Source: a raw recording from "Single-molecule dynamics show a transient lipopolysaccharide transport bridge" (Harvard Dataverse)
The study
The authors label one subunit of the machine (LptA, B, C, D or E) with a dye and film single molecules in bacteria, inferred to be live Escherichia coli. By general knowledge, these proteins carry LPS from the inner to the outer membrane.

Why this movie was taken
It is one of many recordings made to track labelled subunits under different conditions, with controls. Grey spots are LptA, the periplasmic subunit (tag and dye unknown). According to the file name, arabinose was added to induce LptC(G153R), a mutant with disrupted binding to LptA; the dose is unknown. No stimulus is recorded during the movie. TIRF lights only the cell side next to the coverslip; cell outlines are not shown. These are the first 150 frames of a 400-frame, 41 s recording, 0.10 s apart (0 to 15.2 s), in a spot-rich 30.7 µm square at 0.080 µm per pixel. Frames are lightly smoothed, with one static background subtracted and fixed contrast; the brightest objects saturate. Bleaching and drift are not corrected. Spots are diffraction-limited and can vanish by bleaching, blinking or leaving the lit zone; some may be dye on the glass. Brightness and spot counts cannot be compared between movies.

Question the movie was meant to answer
How do single LptA molecules move, or stay in place, when LptC(G153R) is induced?

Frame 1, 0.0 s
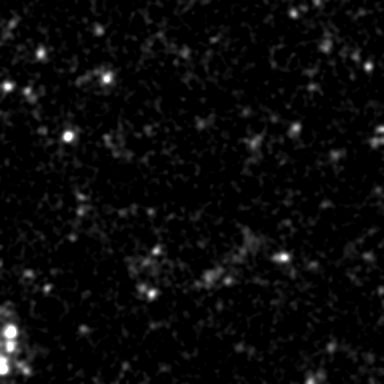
LptA is the periplasmic link in the machine that moves LPS to the surface of *E. coli*. From other work, LptB2FG uses ATP to extract LPS from the inner membrane and passes it to LptC. LptA joins LptC at one end and LptD, held with LptE in the outer membrane, at the other, so LPS can slide along a continuous protein groove across the periplasm. An LptA built into a bridge should be nearly stationary, whereas a free one should diffuse through the periplasm fast enough to smear within a tenth of a second. LptC(G153R) binds LptA poorly, so the experiment asks whether inducing it leaves LptA without a stable anchor. Any wild-type LptC still present could keep some bridges intact.

At the start, labelled LptA appears in two forms. Scattered compact spots are molecules that barely moved during the exposure, perhaps bridge-bound or held by LptD alone, though some may be dye on the glass. Fainter hazy patches, a few micrometres long and so about bacterium-sized, probably contain mobile LptA blurred by diffusion, or out-of-focus molecules. The saturated cluster near one edge is probably several molecules or an aggregate. One frame cannot show how long any spot stays put.

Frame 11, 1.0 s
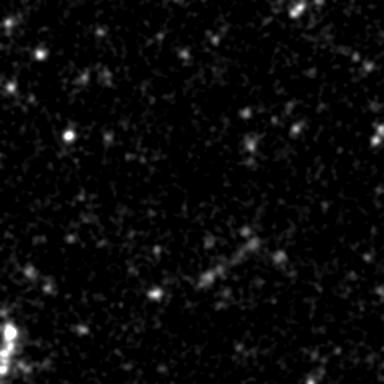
LptA behaves in several ways within this second. The brightest isolated molecule stays within about 0.1 µm, as do several other spots, far too still for free periplasmic protein. They may be held by LptD or remaining wild-type LptC, but glass-stuck dye would look the same. One spot near the field's edge instead wanders over roughly 0.5 to 0.8 µm while that bright neighbour stays put, ruling out stage drift. It is probably LptA on a slow carrier, such as an inner-membrane complex, or two molecules alternately visible.

Another compact spot persists through 0.7 s and is gone by 0.8 s, leaving only faint haze. LptA could have let go, but bleaching, blinking or leaving the lit zone would also explain it.

The elongated patch, about 6 µm long, keeps its outline as its inner texture changes. That supports mobile LptA confined in a long cell or two end-to-end cells.

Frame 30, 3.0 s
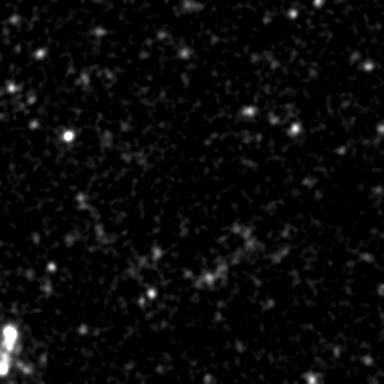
LptA remains a mixture of long-held and mobile or intermittently visible molecules. The brightest isolated spot has now stayed in place for 3 s and several dimmer ones keep their positions, so long holding still occurs with LptC(G153R) induced, through LptD, residual wild-type LptC or, less interestingly, dye on glass.

Losses continue. Toward the bright edge cluster, one LptA spot holds its site through 2.7 s and is gone at 3.0 s, when another spot about 1.8 µm away brightens. A faint signal was already at that second site, so this need not be a jump. Another spot, elongated at 1.0 s, dims after 1.6 s and shifts about 0.2 µm, probably because one of two close molecules was lost.

Disappearance alone is weak evidence of release: a spot in the middle of the field nearly fades at 2.0 to 2.3 s, then brightens at almost the same place, suggesting blinking or, less likely, rebinding. The elongated patch keeps its outline, consistent with mobile LptA confined by a cell.

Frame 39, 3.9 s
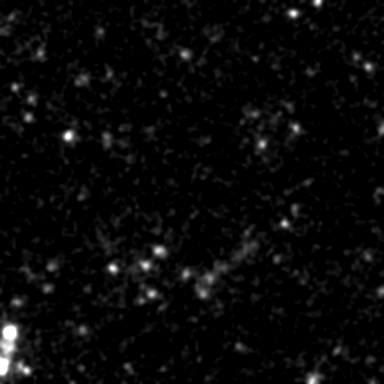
LptA spots now brighten as well as vanish, though the clearest case is not a new arrival. Beside the elongated patch, a site that has been occupied since 0.0 s roughly doubles in brightness between 3.0 and 3.5 s and keeps its place within about 0.2 µm through 3.9 s. A second LptA joining it, or a dark dye recovering, would explain this; capture of the only molecule there would not. Closer to the patch, a genuinely new spot brightens at 3.1 s, nearly disappears at 3.3 s, and returns at almost the same place by 3.5 s, which favours blinking over release and recapture. If mobile LptA was caught there, LptD or residual wild-type LptC could be the partner. Two more spots nearby appear from about 3.7 s, too late to judge their stability.

Elsewhere, a spot visible from about 3.5 s persists while an older one 2.8 µm away fades only by 3.9 s. Their overlap rules out one molecule simply relocating. The brightest isolated spot remains anchored and the patch keeps its outline, so held and mobile-looking LptA still coexist.

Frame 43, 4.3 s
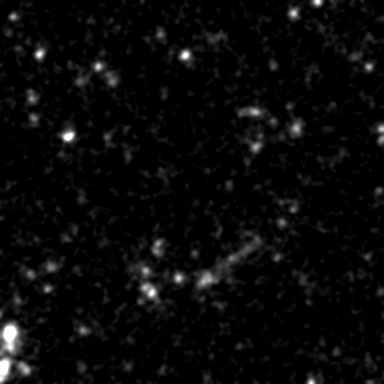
LptA shows an intermediate behaviour here: slow movement as a compact unit. Next to the elongated patch, one spot shifts in the same general direction at every frame, covering about 0.7 µm in 0.4 s without smearing, while the brightest isolated molecule stays put, so drift is not the cause. That is too slow for free periplasmic LptA, so it probably rides on an inner-membrane complex, perhaps with residual wild-type LptC. Four steps are too few to call the motion directed; diffusion could produce them.

In the neighbouring group, one LptA holds its site while another appears about 0.9 µm away at 4.0 to 4.1 s and lies closer by 4.3 s. A third dims over two frames and is gone by 4.2 s. Gradual loss fits several dyes or departure from the lit zone better than one-step bleaching of a single dye.

The patch loses a bright spot at one end by 4.0 s, becomes smoother, then brightens near that end by 4.3 s, as expected for confined LptA redistributing.

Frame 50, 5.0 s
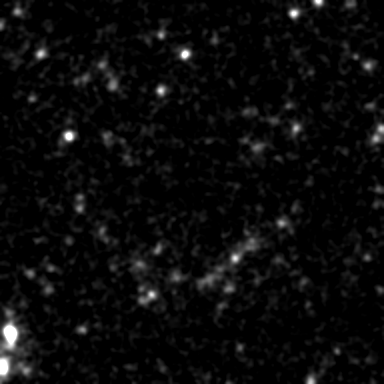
LptA can sharpen into a held spot even inside the elongated patch. A site a little past midway toward the far end rises out of the haze from 4.3 s, is compact by 4.6 s and brightest at 5.0 s, shifting by only about 0.2 µm, while the end that was brighter becomes diffuse. Mobile LptA was probably captured there, by LptD or residual wild-type LptC, though a recovering dye or several overlapping molecules would look similar. The gradual rise over several exposures fits overlap or repeated short stops at least as well as one clean capture.

The LptA beside the patch, apparently the earlier slow mover, now stays within about 0.2 µm until it dims at 5.0 s. This weakens any case for directed travel and better fits diffusion with pauses.

Elsewhere, a 2 µm arc fades within about 0.2 s, perhaps LptA moving along a cell envelope. Another site brightens at 4.5 s and persists as two lobes about 0.9 µm apart, probably two molecules. A compact spot appears only at 5.0 s, so its stability is unknown. The brightest isolated molecule remains anchored.

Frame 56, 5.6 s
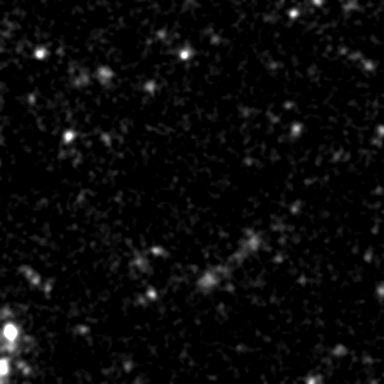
LptA caught in the elongated patch does not stay caught for long here: the compact spot past midway weakens at 5.1 s and has largely merged into the haze by 5.3 s. At 5.4 s LptA gathers instead at the patch's far end, which had been weak until now, and by 5.5 s both ends stand out; the far end is broader at 5.6 s. LptA probably escaped a brief hold and redistributed along the cell, although bleaching in the middle plus arrival of another molecule at the end would look the same.

Elsewhere, a compact LptA bright at 5.0 s is gone by 5.1 s, and a dimmer one appears about 1 µm away at 5.5 s; the dark gap prevents linking them. Of the two-lobed signal, one lobe is lost by 5.2 s while the other persists, dimmer, at its own site through 5.6 s. Separate endings support two molecules rather than one moving between both lobes.

Long holding nevertheless continues: beside the patch, one LptA stays put through 5.6 s, as does the brightest isolated molecule.

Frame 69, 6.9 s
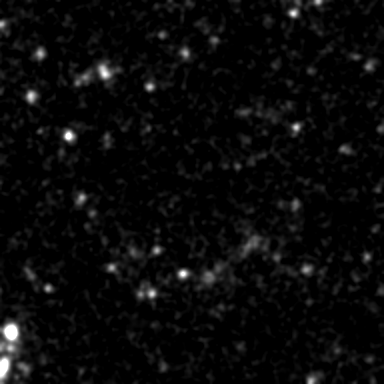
LptA is held at several sites while older holds persist, so induced LptC(G153R) has not left it uniformly mobile. About 2 µm off the near end of the elongated patch, a spot appears at 6.4 s, flickers, and is compact and bright from 6.7 to 6.9 s in the same place. It lies within about 0.3 µm of where LptA stood at 3.1 to 3.9 s before it shifted away, so this may be one docking site used again, by way of LptD or residual wild-type LptC. One dye recovering remains possible. Another molecule appears 0.8 µm from a held neighbour at 6.7 s and is gone by 6.9 s, so some stops are very brief.

Some sites only flicker: a few micrometres from the brightest isolated molecule, a weak spot returns repeatedly within about 0.3 µm and is bright at 6.9 s, suggesting blinking or recapture at one site. A bright LptA spot dims by 6.0 s but keeps its position, so this fading was not release.

Between its ends the patch stays hazy, consistent with confined, mobile LptA, but its far end has stayed brighter than it was before 5.4 s, so part of the LptA there may be held.

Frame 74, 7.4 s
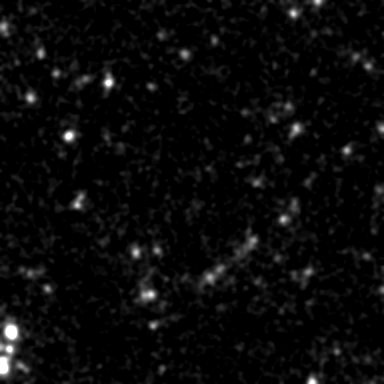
Holds on LptA differ widely in lifetime. The molecule off the near end of the elongated patch stays compact through 7.1 s, dims by 7.2 s and is dark at 7.4 s, about 1 s after it appeared, unless the dye bleached or blinked. A weak association with LptC(G153R) could produce such a short stay, as could release from LptD; the movie cannot identify the partner. By contrast, the brightest isolated molecule remains anchored.

Another LptA signal fades from 7.0 s, is only haze at 7.1 to 7.2 s, then sharpens about 0.9 µm away at 7.3 to 7.4 s. Release, fast diffusion and recapture within one cell would explain this, but the dark gap also allows two molecules. About 2 µm beyond its neighbouring haze, a new spot appears at 7.1 s and stays within about 0.1 µm, probably another capture.

The patch keeps its outline while its interior fluctuates. Its far end sharpens again at 7.1 s at the place first lit at 5.4 s, which suggests LptA keeps returning to that end or stays there under the haze.

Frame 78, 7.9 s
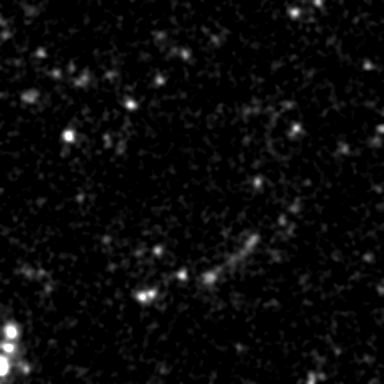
LptA appears to change sites between one exposure and the next: beyond the brightest isolated molecule, the compact spot that appeared at 5.5 s keeps its position through 7.7 s, a hold of about 2 s, then lies about 0.8 µm away at 7.8 s and stays there at 7.9 s. Quick release and recapture, perhaps by LptD or residual wild-type LptC, would explain this, and the two sites are never lit together. One dye going dark as another recovers would still look the same.

A brighter LptA nearby vanishes by 7.5 s. A spot sharpens about 1.6 µm away at 7.7 s, pauses through 7.8 s, and is replaced by one a further 1.5 µm away at 7.9 s. This could be serial hopping, but the dark gap and long steps make separate molecules equally plausible.

Just off the patch's near end, the site that went dark at 7.4 s is faintly lit again by 7.5 s and bright by 7.9 s, within about 0.2 µm. Such a short gap favours a blink during one longer hold over release and a fresh capture. The brightest isolated molecule dims at 7.5 s and recovers in place, so brief dimming need not mean release.

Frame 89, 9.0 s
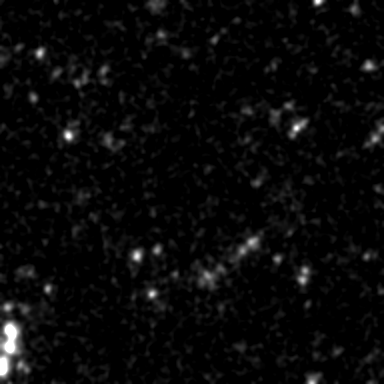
Holds on LptA last from tenths of a second to many seconds, and neighbouring molecules end theirs independently. The LptA just off the patch's near end stays compact through 8.7 s and is abruptly dark at 8.8 s. If the gap at 7.4 s was a blink, it had been held for about 2.3 s; release or one-step bleaching would both end it this sharply. Nearby, one of two LptA molecules 0.8 µm apart dims by 8.1 s and is nearly gone by 8.3 s, while its partner keeps its place through 9.0 s, so local focus loss is unlikely. At the field's edge, a bright LptA present since 0.0 s fades from 8.3 s and is gone by 8.8 s.

New signals replace some of the losses. Beyond the patch's far end, a spot appears by 8.4 s and stays at nearly the same site, becoming two-lobed at 9.0 s, probably as a second molecule becomes visible.

Within the patch, LptA sharpens at 8.3 s at nearly the place where it did at 4.3 to 5.2 s, and has blended into the haze by 8.6 s. A repeated stop at one place fits brief capture at a fixed partner, though chance overlap could mimic it. The brightest isolated molecule remains anchored.

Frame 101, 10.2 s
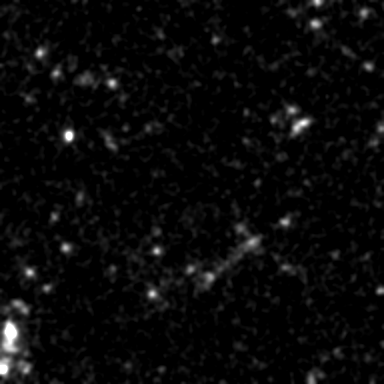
LptA takes up a clear new hold beside a molecule that has been still since 0.0 s. Beyond the patch's far end, a second spot appears at 9.0 s about 0.6 µm from the old one, stays within about 0.1 µm and is still bright at 10.2 s. Both are visible together throughout, so these are two molecules. LptD or residual wild-type LptC could have caught the newcomer, although a recovering dye would look the same.

Near the bright edge cluster, LptA signal is dim and spreads over 1 to 1.5 µm from 9.0 to 9.8 s, then is compact by 10.0 s. It settles within about 0.1 µm of the spot held there from 0.0 to 2.8 s, so this is a return to an old site, either re-used by mobile LptA or marked by one flickering dye. Elsewhere, a bright LptA absent at 9.2 s appears by 9.4 s, holds its site through 10.0 s and dims in place at 10.2 s. Another, bright at 9.0 s, is gone by 9.2 s while two neighbours remain.

The two-lobed signal seen at 9.0 s fades one lobe after the other by 9.3 s, so it was two molecules or one shifting about 0.6 µm. In the patch, a compact LptA stands about 1 µm short of the bright far end from 8.9 to 9.6 s, another brief hold. The brightest isolated molecule stays anchored.

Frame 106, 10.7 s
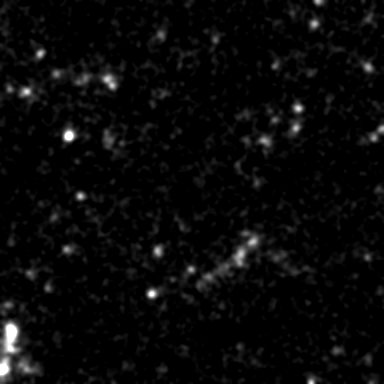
LptA ends one hold while its close neighbour keeps another. Beyond the patch's far end, the signal that looks like a smear nearly 2 µm long at 10.2 s is two held molecules about 0.6 µm apart; the one that arrived at 9.0 s dims at 10.3 s and is gone by 10.4 s, after about 1.3 s, while the one present since 0.0 s stays exactly in place. Release or bleaching would explain the loss, and an undisturbed neighbour rules out drift or refocusing. About 1.6 µm away, LptA signal that wandered by roughly 0.5 µm from 10.1 s becomes compact at 10.5 s and persists through 10.7 s, a better candidate for mobile LptA being caught by LptD or residual wild-type LptC.

Elsewhere, LptA disappears from one site by 10.4 s while a spot about 2 µm away brightens, and signal returns at the first site at 10.6 s as the second is lost. This could be release, recapture and return, but both are faintly visible at 10.3 s and the returning signal has two lobes, favouring several blinking molecules.

In the patch, LptA stays concentrated at the far end, and a second compact spot forms about 1.2 µm short of it by 10.5 s, perhaps another brief capture. The brightest isolated molecule stays anchored.

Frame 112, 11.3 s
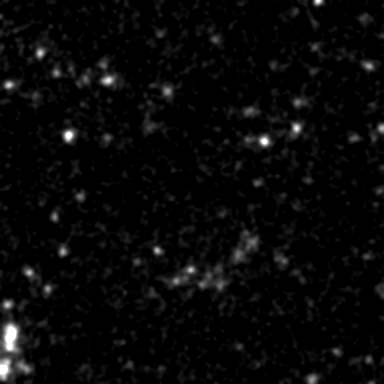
LptA held since the start of the movie is lost here. The bright compact molecule a few micrometres off the dimmer, near end of the elongated patch, in place since 0.0 s, is still compact at 10.8 s as a faint streak appears between it and the patch; by 10.9 s the spot is gone and only haze remains there. It had stayed within about 0.1 µm for nearly 11 s. Escape partway through one exposure could leave both spot and streak, but bleaching plus a second, mobile molecule would look the same.

Within the patch, the compact LptA that formed at 10.5 s moves slowly toward the near end, about 0.3 µm by 11.3 s, without dissolving into haze. That is far too slow for free periplasmic LptA and suggests a membrane-bound carrier. LptA signal also builds at the near end from 11.0 s, and a dark gap opens midway at 11.2 to 11.3 s, with the two parts lying at different angles. This mildly favours two end-to-end cells over one long cell, although uneven mobile signal could also leave a gap.

Elsewhere, an LptA that appeared at about 10.6 s fades by 11.0 s and returns at the same site from 11.1 s, suggesting blinking or recapture. The brightest isolated molecule stays anchored.

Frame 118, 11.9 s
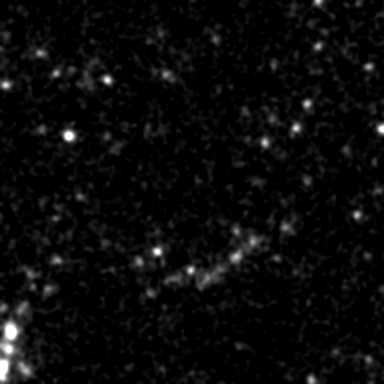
LptA is arrested anew outside the elongated patch. Well beyond its far end, a compact spot absent at 11.4 s appears at 11.5 s and holds within about 0.1 µm through 11.9 s. Capture by LptD or residual wild-type LptC is likely, but with no preceding haze, dye recovery fits equally well.

Inside the patch, the slow-moving LptA comes to rest: having shifted about 0.6 µm toward the near end between 10.5 and 11.5 s, it stays within about 0.1 µm through 11.9 s, dimming at 11.7 s. It stops close to where LptA sharpened at 4.3 to 5.2 s and 8.3 s. A carrier in the inner membrane meeting a fixed partner would behave this way, though two molecules appearing in turn could imitate it. About 1.8 µm away, the far end keeps its own bright LptA signal. The dark gap fills by 11.4 s, so uneven mobile signal explains it better than the cell boundary I mildly favoured at 11.3 s. Just off the near end, another spot stays put throughout, so held and mobile LptA probably share this envelope.

Near that spot, two sites about 1.6 µm apart trade brightness: one dims as the other brightens at 11.4 s, then this reverses by 11.9 s. Their overlap for several frames favours two fluctuating molecules over one shuttling. The brightest isolated molecule remains anchored.

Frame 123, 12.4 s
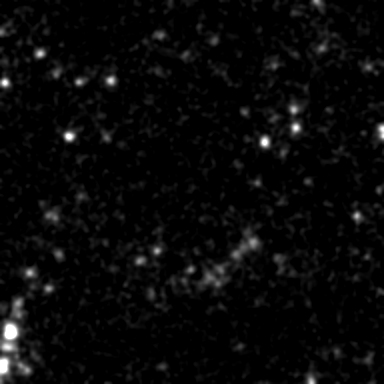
LptA gives a good candidate here for a quick change of site. In a group of three held spots beyond the patch's far end, one keeps its place, flickering, through 12.2 s, fades at 12.3 s, and a spot appears about 1.1 µm away at 12.4 s. Its two neighbours stay put, so drift is excluded. Release and recapture by LptD or residual wild-type LptC would fit, but so would one dye darkening as another recovers. One neighbour brightens in place from 12.0 s, so a second LptA may have joined it.

Near the bright edge cluster, a short streak sharpens by 12.2 s into a spot that lasts through 12.4 s, at the same site that held LptA at 0.0 to 2.8 s and 10.0 s. Mobile LptA may be docking there again, but repeated return to one point also fits a flickering dye. Just off the patch's far end, LptA gathers at 12.1 s, blurs and is gone by 12.3 s.

Inside the patch, the LptA that came to rest at 11.5 s stays within about 0.1 µm through 12.3 s and is blending into haze at 12.4 s, a hold of about 0.9 s, while the far end stays bright. The molecule arrested well beyond that end at 11.5 s and the brightest isolated one remain anchored.

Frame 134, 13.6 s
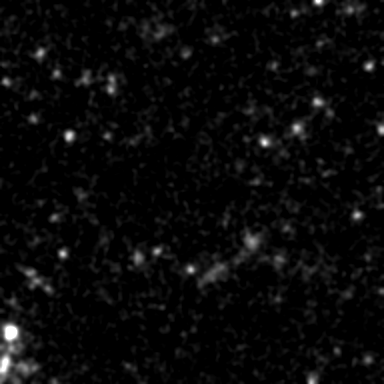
LptA at the suspected change-of-site pair now looks more like two molecules: the site that darkened at 12.3 s is lit again at 12.6 s while the newer site stays bright, and both show at 13.1 to 13.2 s. This weakens the single-hop reading from 12.4 s, although one LptA visiting both sites within an exposure remains possible. By 13.6 s the main spot there lies about 1.5 µm from where it was at 13.4 s, so these holds are short or the dyes are flickering.

A bright LptA in the same group dims by 12.6 s, is faint at 12.9 s and recovers in place at 13.1 s, favouring blinking over release and recapture. The molecule arrested at 11.5 s remains, a hold of over 2 s, and the brightest isolated one dims briefly but stays anchored.

Just off the elongated patch's near end, the LptA seen there since about 9.8 s stands clear again at 13.6 s after fluctuating haze around it subsides. It has kept its place for almost 4 s, so this is a continuing hold rather than a new capture. Between its ends the patch becomes smoother, as expected for mobile LptA, while the far end keeps a brighter signal.

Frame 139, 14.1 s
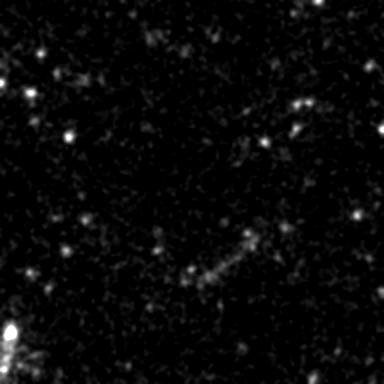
LptA again shows stops of very different durations. A few micrometres from the brightest isolated molecule, a dim spot at 13.4 to 13.5 s fades by 13.7 s, then a much brighter one lights up at 13.8 s within about 0.3 µm and keeps its place through 14.1 s. LptA was probably caught there again, by LptD or residual wild-type LptC, though a recovering dye would switch on as sharply and the high brightness allows more than one molecule.

About 6 µm away, a two-lobed LptA signal gathers into one spot between the lobes at 13.7 s, peaks at 13.8 s, and spreads into haze by 14.0 s. Haze left behind mildly favours brief capture and release over bleaching, although other mobile molecules could supply it.

In the group beyond the elongated patch's far end, one LptA shifts roughly 0.5 µm by 13.9 s, and a second appears about 1 µm from it at 14.0 s; both then coexist, so at least two molecules are likely.

LptA just off the patch's near end dims but stays put. The patch becomes a narrower continuous band, brightest at the far end, with no new hold along its length.

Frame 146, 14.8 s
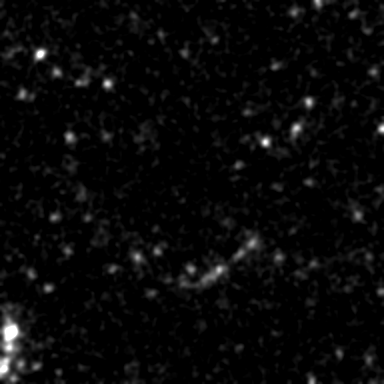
LptA loosens at one site while gathering at others. In the group farthest from the elongated patch, a compact, very bright LptA at 14.2 s becomes two-lobed at 14.3 s, is brighter at a second site about 0.7 µm away by 14.4 s, spreads and dims, is lost at 14.7 s, and partly returns near the second site at 14.8 s. Release and recapture within a small region would do this, but two close molecules blinking independently fit equally well. The brightest isolated spot meanwhile falls to about half its brightness at 14.6 to 14.8 s without moving, so dimming there is not release; a step to half suggests more than one dye at that point, or a blink.

Inside the patch, LptA stays concentrated at the far end, and a compact spot appears at 14.7 s about a third of the way along from the near end, roughly 1.6 µm from the earlier stopping place. It is dimmer but in place at 14.8 s, too brief to separate capture from chance overlap. A narrow dim gap reopens between the two, but the earlier gap filled, so it is weak evidence for two cells.

In the group beyond the far end, one of the two molecules that coexisted at 14.0 s is lost by 14.3 s, while its neighbours hold.

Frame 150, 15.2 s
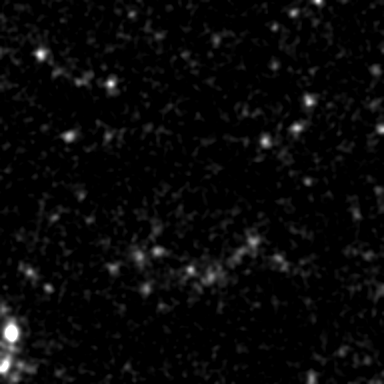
LptA makes a plausible local release and recapture below the near end of the elongated patch. Faint compact signal at 14.8 s, at the site that lost its long-held molecule at 10.9 s, weakens, becomes a dim streak at 15.0 to 15.1 s, then sharpens about 0.5 µm away at 15.2 s. Two neighbours stay in place, so drift is not the cause, though two blinking dyes remain possible.

Far from the patch, LptA signal flashes at 15.0 s within about 0.1 µm of a site that was occupied from 0.0 to about 9 s, and one exposure later only a diffuse streak 2 to 3 µm long ends near it. Mobile LptA stopping briefly at an old docking site would fit, but so would one blink of a dye that never left, beside other mobile molecules.

Inside the patch, the spot near its near-end third spreads into broad haze by 15.1 s, while the far-end signal persists where it first gathered at 5.4 s, either a hold of nearly 10 s or repeated occupation of one place. The brightest isolated spot partly recovers in place, and several bright LptA molecules elsewhere stay put. Mixed, mostly independent holding thus continues with LptC(G153R) induced; the partner holding LptA remains unidentified.

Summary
From other work, LptB2FG extracts LPS from the inner membrane and passes it to LptC. LptA carries it across the periplasm to LptD and LptE in the outer membrane. A bridged LptA should be nearly still; a free one should blur within one exposure. G153R in LptC is detrimental for growth [PMC4986956], and LptA is degraded when LptC, LptD or LptE is depleted [PMC3944529].

Through 15.2 s, labelled LptA showed a mixture of behaviours. Several sites stayed lit in place from 0.0 to 15.2 s. Others ended after long holds: one molecule off the elongated patch's near end lasted 10.8 s. Shorter stops lasted about 1 to 2 s, as at 5.5 to 7.7 s, 6.4 to 8.7 s (with a dark moment at 7.4 s) and 9.0 to 10.3 s. Within the patch, hazy signal kept a bacterium-like outline, consistent with mobile LptA in an envelope, but was not free of holds: the far end gained a bright signal at 5.4 s that stayed to the end. Between the ends LptA sharpened for about a second or less at a time, and once moved slowly as a compact spot (10.5 to 11.5 s) before resting for 0.9 s. Some signals suggested release and recapture (7.7 to 7.8 s, 14.8 to 15.2 s); the one at 12.4 s later looked more like two molecules. I saw no field-wide change in behaviour.

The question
Partly answered. With LptC(G153R) induced, LptA is neither uniformly free nor uniformly fixed: stationary, briefly held, slowly moving and diffuse signals coexist. The best evidence for real holding lies inside cell-shaped signal, such as the far end of the patch (5.4 to 15.2 s) and the stop at 11.5 to 12.4 s. The brightest isolated spot is the stillest but weak evidence, because nothing cell-shaped surrounds it. In four companion recordings that do show cell outlines, 15 to 43% of long-lit sites lay more than 0.4 µm from any cell, so stillness alone can mean dye on the glass.

The movie cannot show that the mutant caused any of this. Two uninduced companion recordings also contain both still and moving LptA, with no clear separation from two induced ones in the share of long holds on cells. Nor does it identify the holding partner: LptD and residual wild-type LptC are candidates. Blinking, bleaching and overlapping molecules prevent reliable hold lifetimes by eye; several apparent new captures fell on sites already used earlier.

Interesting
1. *LptA signal returns to old sites.* One site near the field's edge is lit from 0.0 to about 8.7 s, goes dark, and is lit again from about 13 s within 0.1 µm. Inside the patch, LptA stopped near one place at 4.3 to 5.2 s, 8.3 s and 11.5 to 12.4 s. These could be lasting LptDE docking sites reused by different LptA molecules. Confidence is low, as a blinking dye fits the first and chance overlap the second. Two-colour imaging with LptD, plus fixed cells to measure blinking, would test it.

2. *Some LptA moves slowly without smearing.* Compact spots shifted about 0.7 µm in 0.6 s (0.4 to 1.0 s), 0.7 µm in 0.4 s (3.9 to 4.3 s) and, inside the patch, 0.6 µm in 1 s (10.5 to 11.5 s), the last two then pausing. They may ride an inner-membrane complex. Confidence is low to moderate. Simultaneous tracking with LptB or LptC would show whether they move together.

3. *LptA lingers at the ends of the patch.* The near end is bright for most of the movie and the far end from 5.4 s. Long-lived docking near the poles would explain this, as would slower motion there, which is known for cytoplasmic proteins [PMC9374337]. Confidence is low, because it is one patch. Its 6 µm length is not evidence of blocked division, since uninduced companions show rods and dividing pairs of about 5 to 6 µm. Averaging LptA positions over many outlined cells, with and without arabinose, would test it.

